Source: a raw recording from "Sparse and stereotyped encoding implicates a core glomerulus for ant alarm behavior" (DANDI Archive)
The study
The authors image odour-evoked calcium responses in the antennal lobe, the brain's first smell centre, of living clonal raider ants (Ooceraea biroi). Ants were given alarm pheromones, general odorants or paraffin oil (negative control), to ask how alarm pheromones are represented across glomeruli and how alike this is between individuals.

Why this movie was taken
It is one of many recordings, from the unilateral alarm pheromone set, and was not chosen for what it shows. A worker 97-104 days into adulthood received 3% 4-methyl-3-hexanol, an alarm pheromone, from 2.3 to 7.3 s. Olfactory sensory neurons express GCaMP6s (brighter when calcium rises); their axons end in the glomeruli. Right antennal lobe, two-photon; up is lateral, right is anterior, though the picture may be rotated or mirrored. Left panel: fluorescence. Right panel: largest rise over baseline (first two volumes) among the planes, black 0% or less to white +280%; falls are not shown. 40 volumes, about 1.2 s apart, 0 to 47.18 s; 0.385 µm per pixel. Each frame projects 8 of 33 planes (35-140 µm deep), so depth is lost. Sideways movement was corrected; depth drift and bleaching were not, and movement can cause speckle, patches or bright edges on the right.

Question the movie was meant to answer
Does calcium change in the antennal lobe around the odour, and if so where, when and for how long?

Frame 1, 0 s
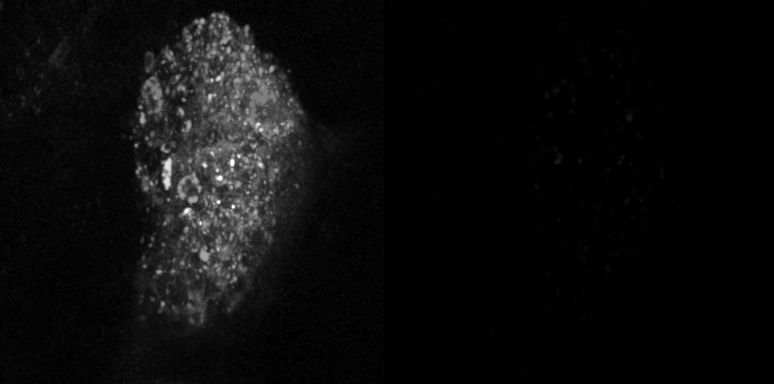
The antennal lobe of this ant is where olfactory sensory neurons from the antenna deliver their signals. In insects generally, neurons sharing an odorant receptor converge on the same glomerulus, where their axon terminals contact projection neurons and local interneurons; clonal raider ants have about 500 glomeruli, far more than a fruit fly. An odorant that binds its receptors depolarises those neurons, spikes reach the terminals, and calcium enters through voltage-gated channels to drive transmitter release. Because GCaMP6s sits in the sensory neurons, the movie reports this input, not the output of the lobe. The experiment asks which glomeruli 4-methyl-3-hexanol, an alarm pheromone, recruits from 2.3 s.

The lobe is now at rest, before odour. Sensory axons fill an elongated, densely granular neuropil, with resting fluorescence in many small bright spots and a few larger rounded or ring-like profiles. Some are probably glomeruli or parts of them, others axon bundles or bright deposits, and the depth projection overlays them. Resting brightness reflects indicator amount as well as calcium, so bright spots need not be active. The change map is almost empty, as it must be because this volume helps define the baseline; its faint flecks are most likely noise or slight movement.

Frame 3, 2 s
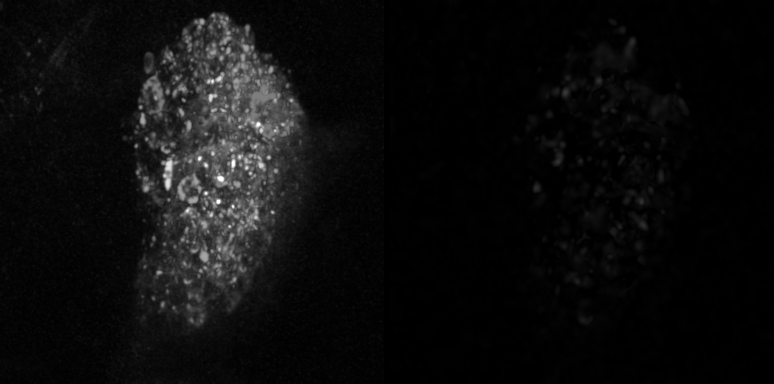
The lobe shows no clear odour response yet. This third volume was acquired at about 2.4 s, just as the valve opens, so little or no odour has probably reached the antenna. Once it does, receptor currents and spikes need only a fraction of a second to reach the terminals, but GCaMP6s rises more slowly and each volume takes 1.2 s, so an early response would be weak.

Between the first two volumes the texture of the terminals already shifts slightly. Now faint, small rises are scattered over the whole lobe, with dim patches at its lateral tip and anterior edge, none averaging more than about 30%. At the same time the neuropil is rearranged more strongly: some bright spots shrink or vanish, others appear, and the ring-like profile looks more complete. Calcium entry would brighten glomeruli in place, so the brain has probably shifted slightly in depth. The same ant given paraffin oil alone shows a similar lobe-wide flicker at this moment, so the dim patches are probably movement too; only a rise that grows in the same place would show calcium entry.

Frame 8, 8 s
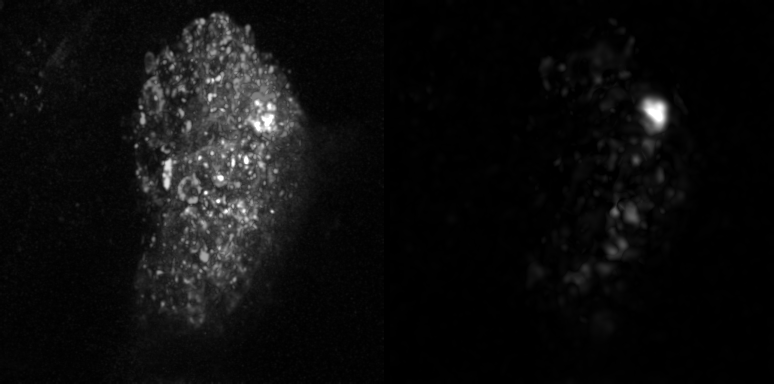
Sensory axons ending near the anterior edge of the lobe's lateral half are now responding strongly, probably because neurons tuned to 4-methyl-3-hexanol are firing and calcium is entering their terminals. This spot stays near the noise level until about 5 s, rises weakly at 6 s (roughly 20%) and clearly at 7 s (roughly 95%), and by about 8.5 s exceeds 200%. Its growth in one place, with a cluster of terminals brightening in the raw fluorescence, separates it from movement speckle. At about 10 µm across, it is probably one glomerulus or a few adjacent ones.

The dim anterior patch at 2 s did not grow over the next two volumes, so it was probably not early odour input.

Calcium lags valve opening by nearly 4 s and still climbs just after closure at 7.3 s. Slow odour delivery and clearance, plus GCaMP6s kinetics, could explain both. Weaker patches now form a chain toward the medial end. They rise in step with the focus, the strongest from a few per cent at 6 s to about 80%, and their raw fluorescence brightens too. At 5 s the lobe was displaced about as much from its baseline without showing this chain, and paraffin oil alone in the same ant raises no such lasting group. The odour is therefore probably recruiting further, weaker glomeruli, although axons passing at other depths could contribute.

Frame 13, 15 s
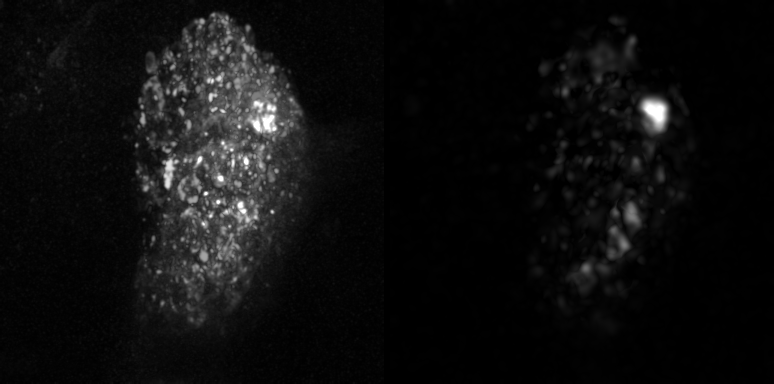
The responding sensory terminals reach their calcium peak only after the valve has shut at 7.3 s, and hold it high. The lateral anterior focus, probably one glomerulus or a few, grows to a maximum at about 10–11 s and then begins a slow decline: by about 14.5 s its saturated core has shrunk by nearly half and the same terminals have lost roughly a sixth of their rise in the raw fluorescence. Clipping hides part of this fall in its centre. GCaMP6s decays over seconds, but so broad a peak suggests that calcium entry continues, perhaps because pheromone arrives late and lingers around the antenna, or because the neurons keep firing. The focus does not spread, so strong input stays confined to those terminals.

In the medial half, a few weaker patches strengthen to about 50–115% by 10–11 s and keep their places and shapes. Rising and peaking with the focus, and accompanied by raw brightening, they are probably weakly recruited glomeruli rather than displaced bright tissue. The patch beside the main focus fades sooner, perhaps reflecting weaker drive. Late haze at the lateral tip arrives with fine speckle and stripes across the lobe, so it is probably movement.

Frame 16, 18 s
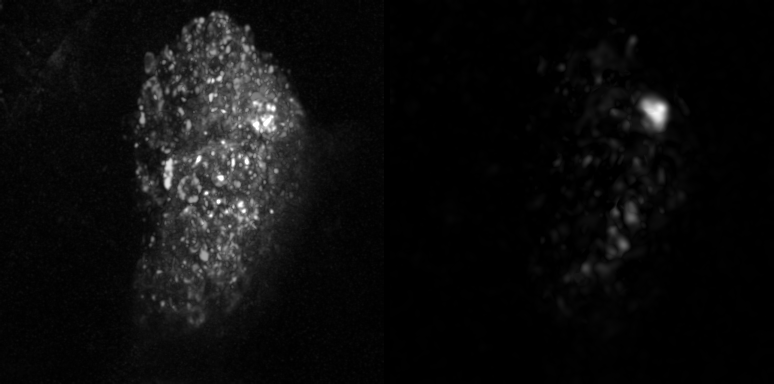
Calcium in the strongly responding sensory terminals is now clearly falling, so removal outpaces entry and the slow decline that set in before 15 s continues. The lateral anterior focus dims a little with each volume from 15 to 18 s. Its saturated core shrinks and disappears and its medial-posterior part turns greyer, while the same terminals fade modestly in the raw fluorescence. The focus keeps its place and outline, as expected if pumps and exchangers are clearing calcium from a fixed set of axon endings.

The fall is slow: about 11 s after valve closure, the focus is still by far the strongest signal. GCaMP6s unbinding alone would probably be faster, so some firing probably continues, driven by residual pheromone or slow receptor shut-off.

The weaker medial patches dim in parallel without changing shape, which fits weakly recruited glomeruli recovering. However, the lateral haze and fine speckle fade too, so bleaching or a depth shift may contribute to this general decline. No new terminals are clearly recruited.

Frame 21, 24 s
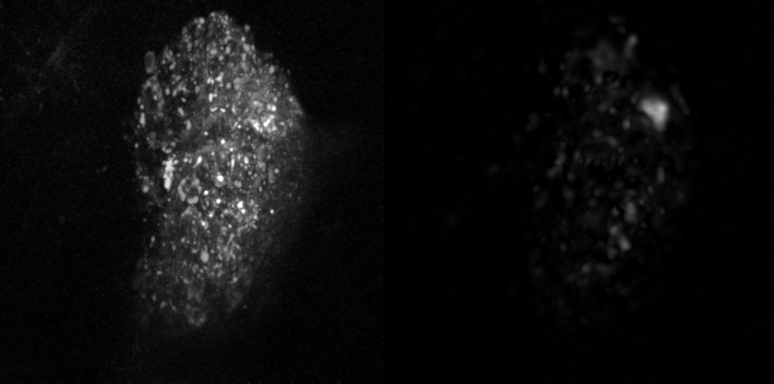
The strongly responding sensory terminals keep clearing calcium, but slowly: the lateral anterior focus dims gradually from 18 to 24 s and loses its near-white core, yet almost 17 s after valve closure it remains the strongest signal in the lobe. Its medial-posterior part fades ahead of the rest, leaving a wedge. This could mean two neighbouring glomeruli, or two groups of axons, with different drive or clearance, although a small depth shift could also trim one side.

The weaker medial patches dim in the same places, in step with the focus, which supports weak recruitment by the pheromone. Meanwhile, the lateral haze and fine speckle grow again by 23–24 s, and the elongated bright body near the posterior edge changes shape, so the brain is probably drifting in depth. Because these signals now rise while the focus falls, uniform bleaching alone cannot explain the decline; recovery of the terminals is more likely. No new focal response appears.

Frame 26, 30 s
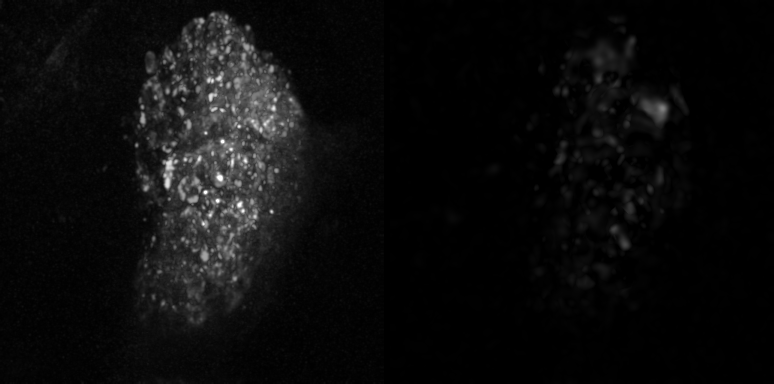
The activated sensory terminals continue their slow return towards rest. Calcium in the lateral anterior focus falls steadily from 24 to 30 s, from light to mid grey, and the bright cluster of terminals at the same site fades in the raw fluorescence. The wedge keeps its place and much of its shape, so the same axons are recovering rather than activity passing to neighbours. About 23 s after valve closure they still stand above the rest of the lobe. Removal therefore exceeds entry only slightly, probably because some firing continues or because these terminals clear calcium slowly; input imaging alone cannot separate the two.

The weaker medial patches also dim in place, while the lateral haze hardly changes, again arguing against uniform bleaching as the only cause. A faint curved band beside the focus and a thin line across mid-lobe become clearer by 29 s, but they come with shifting texture elsewhere and are probably depth drift, not late recruitment.

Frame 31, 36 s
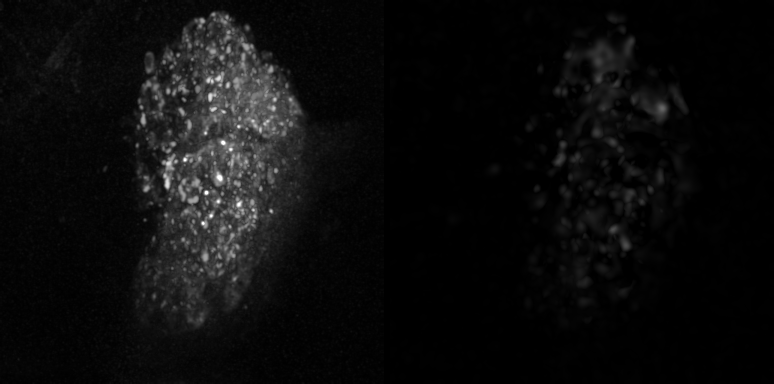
The activated sensory terminals are now close to rest, as calcium removal gradually completes what the alarm pheromone started. From 30 to 36 s the lateral anterior focus fades from mid to dark grey without moving, and about 29 s after valve closure its tip stands only a little above the lateral haze. The decline is not perfectly smooth: the focus pauses near 31 s, but fine speckle rises across the whole lobe in the same volume, so this is probably movement rather than renewed firing.

The medial patches now part company. Those nearer the middle of the lobe have sunk to about 10–15%, hardly distinguishable from the surrounding speckle, as expected of weakly recruited terminals that have recovered. A more medial one brightens briefly at 31 s with the lobe-wide speckle and still holds nearly half its peak; either it recovers more slowly or a depth offset now adds to it. A similar patch appears beside the elongated bright body at the posterior edge, where drift changed the texture earlier. Patches at this late stage are therefore a poor guide to firing, but that does not undo the earlier medial rise and fall. The lateral haze persists as the focus falls, so recovery still explains that decline better than bleaching alone.

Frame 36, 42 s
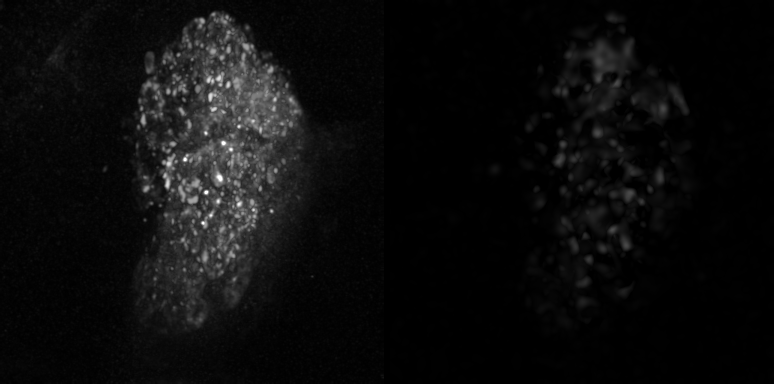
The activated sensory terminals have almost completed their recovery: calcium in the lateral anterior focus sinks from 36 to 42 s until it no longer stands out from the drift-related patches around it. The fall is gentle and in place, most of it by about 40 s, with little change after that. About 35 s after valve closure, a faint remnant could be a last trace of raised calcium, but it could equally be a baseline offset from depth drift, so the exact end of the response cannot be read.

Elsewhere the lateral haze, the streak at the anterior edge and the remaining medial patches hold roughly steady while the focus fades, and fine speckle spreads through the lobe. The lobe also looks steadily less like its resting baseline. Signals that outlast the focus in this way are more likely slow depth drift than odour-driven firing. This applies to the late medial residue, not to the earlier medial rise that grew and decayed with the focus. No new glomerulus is clearly recruited.

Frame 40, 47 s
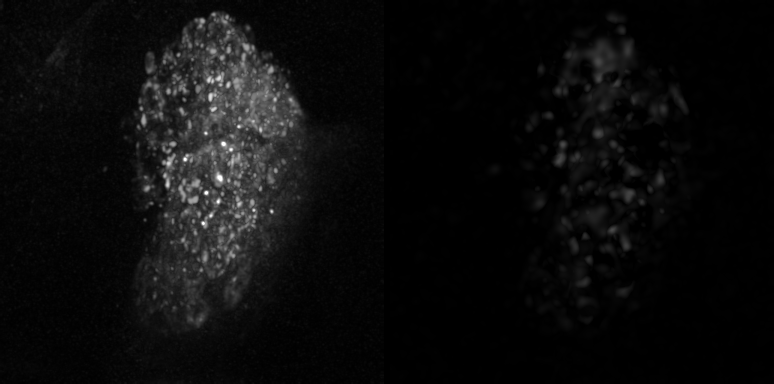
The sensory terminals stay close to rest, with no late or rebound firing visible. From 42 to 47 s the site of the lateral anterior focus keeps only a dim remnant, which fades slightly in the last two volumes. The streak at the anterior edge and the lateral haze dim with it, so this is no larger than drift or flicker. The remaining patches hold their places and shapes, as a lasting depth offset from the baseline volumes would leave them. A trace of raised calcium cannot be excluded.

Over the whole movie, calcium therefore rises strongly in one place, probably one glomerulus or a few neighbours, and more weakly in a few medial patches that rise with it and mostly decay with it. The focus rises from about 6 s, peaks at about 10–11 s, has fallen to half by roughly 24–27 s, and nears the level of drift by about 40 s, far outlasting the 5 s pulse. That points to sparse, prolonged sensory input from 4-methyl-3-hexanol. The same ant given paraffin oil alone shows only brief lobe-wide flicker and no lasting focus, so solvent or air movement is an unlikely cause. Whether these terminals prefer the alarm pheromone to other odorants is not tested here.

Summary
Olfactory sensory neurons carry odour information from the antenna into glomeruli of the antennal lobe. When they fire, calcium enters their terminals and drives transmitter release; GCaMP6s reports this input, not the lobe's output. At 0–2 s the terminals were at rest, with only faint rises that probably reflect a small depth shift. After the valve opened at 2.3 s, calcium rose weakly at about 6 s and clearly at 7 s in one compact focus, about 10 µm across, near the anterior edge of the lateral half, probably one glomerulus or a few neighbours. By 8.5 s it exceeded 200%. It peaked at about 10–11 s, after valve closure at 7.3 s, then declined in place, reaching half by about 24–27 s and the level of surrounding patches by about 40 s. Weaker medial patches, of about 50–115%, rose with the focus and mostly decayed with it, so they are probably weakly recruited glomeruli; later drift hides their end. No rebound or late recruitment was visible by 47 s.

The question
Yes: calcium rises around the odour, strongly in the sensory terminals of the lateral anterior focus and weakly in a few medial patches. The rise starts at about 6 s, peaks at 10–11 s, and fades until about 40 s. The 0 and 8 s frames show the onset; 24 and 36 s show the slow recovery; 47 s shows little beyond drift-like patches. The same ant given paraffin oil alone shows brief lobe-wide flicker near valve opening but no lasting focus or medial chain, so the response is to the odour rather than to solvent or air. The movie answers clearly for the focus and fairly well for the medial patches. Overlapping glomeruli may be merged, decreases are hidden, and planes outside the projection were not seen. The exact end is uncertain. Without other odorants, this trial cannot show that the response is specific to alarm pheromone. Sparse input does agree with other work, in which two related alarm pheromones activate only a small fraction of this ant's roughly 500 glomeruli (PMC11265976).

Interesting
1. Calcium outlasts the 5 s pulse by about 30 s. Lingering odour, continued sensory firing or slow calcium clearance could explain this. The persistence is secure, and recordings from two other ants given this pheromone also start at about 5–6 s and recover over tens of seconds; its cause is not secure. In fruit flies, slow sensory neuron responses to 1 s pulses often do not return to baseline within a 15 s recording (PMC5696509), so persistence can arise in the antenna. Measuring odour at the antenna with a photoionisation detector while recording sensory spikes, and varying pulse length, would separate these.

2. The medial-posterior part of the focus fades first, leaving a wedge by 24 s. It may contain two neighbouring glomeruli, or axon groups, with different sensitivity or clearance. I am only moderately sure, since depth drift could trim one side. Motion-corrected traces from single planes, across several concentrations, would test it.

3. Medial patches rise within about one volume of the main focus and dim during its decline, which suggests that less sensitive receptors recruit additional glomeruli. My confidence is fairly high that the early rise is odour-evoked, because the raw fluorescence brightens in place and paraffin oil does not reproduce it. It is low for how many glomeruli are involved and when they recover, because drift leaves similar late patches. Repeated trials across pheromone doses, using three-dimensional registration, should show whether the same places respond reliably.

